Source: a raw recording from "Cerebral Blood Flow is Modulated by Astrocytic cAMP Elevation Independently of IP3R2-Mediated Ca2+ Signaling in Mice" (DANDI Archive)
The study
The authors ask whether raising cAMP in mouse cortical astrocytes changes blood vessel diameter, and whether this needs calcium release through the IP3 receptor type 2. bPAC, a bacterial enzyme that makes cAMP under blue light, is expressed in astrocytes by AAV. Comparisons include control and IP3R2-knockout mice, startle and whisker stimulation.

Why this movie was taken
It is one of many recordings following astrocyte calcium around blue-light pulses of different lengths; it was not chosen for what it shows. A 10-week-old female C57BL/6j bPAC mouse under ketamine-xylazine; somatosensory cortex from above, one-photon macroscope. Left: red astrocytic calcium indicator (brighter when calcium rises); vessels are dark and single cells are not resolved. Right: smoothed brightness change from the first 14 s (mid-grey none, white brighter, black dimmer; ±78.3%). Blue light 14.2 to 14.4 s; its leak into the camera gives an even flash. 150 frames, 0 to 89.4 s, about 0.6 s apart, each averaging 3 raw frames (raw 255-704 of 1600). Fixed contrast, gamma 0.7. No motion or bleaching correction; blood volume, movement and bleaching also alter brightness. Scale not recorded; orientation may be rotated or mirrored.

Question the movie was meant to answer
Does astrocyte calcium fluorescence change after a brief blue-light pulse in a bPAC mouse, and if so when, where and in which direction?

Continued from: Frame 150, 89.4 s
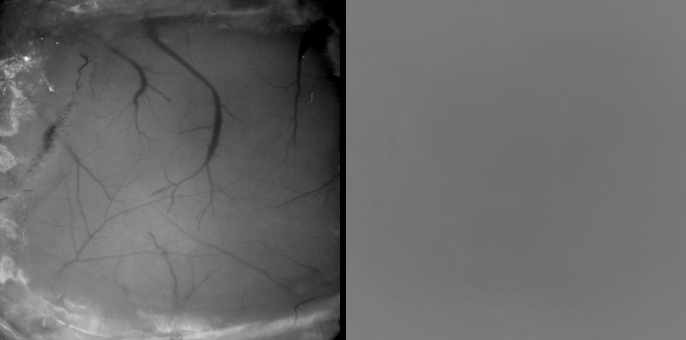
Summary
Astrocytes tile this cortex, and their indicator reports pooled calcium. From 0 to 13.8 s they stayed near rest, as expected under ketamine-xylazine, with a slow downward drift of about 2%. Blue light at 14.2 to 14.4 s should have switched on bPAC and raised cAMP, although cAMP was not measured. By 15.0 s calcium was rising across the exposed cortex. It steepened at 15.6 s, reached the 78% display limit in central cortex by 16.2 s and crested near 16.8 s. Half-rise times differed by only about 0.3 s across the field, so astrocytes probably responded in parallel.

Calcium then fell quickly and in proportion everywhere, to about 57% above baseline in central cortex at 18.6 s and 26% at 22.8 s, presumably as release declined and pumps cleared it. A slower tail left 16% at 31.8 s and 8% at 46.8 s. From about 39 s the regions parted: dimming began on the flank around the smaller veins and spread across the cortex until about 70 s, ending 8-10% below the start. No second surge followed. The large veins held their width to within about 2% and sampled pial arteries to within about 5%, though fine central vessels were hidden at the peak.

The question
Yes, astrocyte calcium fluorescence rises after the pulse. The movie answers this clearly for direction and approximate timing, but only partly for place and cause. The frames at 11.4 and 13.8 s show rest, 14.4 s mainly the flash, 15.0 to 16.2 s the rise, and 18.6 to 25.2 s the fall. The rise is cortex-wide, strongest centrally and weaker at the margins, but saturation hides its peak size and single cells are unresolved. In the same dataset, one control mouse given this pulse showed only the flash, while two other bPAC mice surged, which argues against a light artefact or startle alone. The late dimming (46.8 to 89.4 s) is not clearly calcium. These few recordings cannot show that cAMP or IP3R2 is needed.

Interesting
1. The surge turned over within 3 s, although bPAC-driven cAMP in neurons halves only after about 10 s (PMC8522238). Calcium may inhibit its own release, or stores may run down. I am confident of the single transient, but not of the mechanism. Imaging cAMP and store calcium together, with repeated pulses at varied intervals, would separate these and reveal any refractory period.

2. Central cortex rose further than the flank farthest from the small veins, and kept a lead of about a quarter as both fell by the same fraction, about 15% per 0.6 s near 19 s. Clearance in proportion to the calcium left would do this, with the centre receiving more light or expressing more bPAC. The difference is clear; its cause is uncertain. Mapping bPAC expression and varying light dose, without saturation, would test this.

3. The late dimming moved across the cortex over nearly 20 s, passing 3% below baseline at about 50 s by the small veins and 68 s on the far flank, then levelled without recovering. The two other bPAC mice given this pulse dimmed in a similar order; the control only drifted to about 4% below. Bleaching cannot travel, so a spreading microvascular blood gain or a sequential calcium fall is likelier. Confidence in calcium is low. Recordings without a pulse, a calcium-insensitive red protein, and haemoglobin imaging would distinguish them.

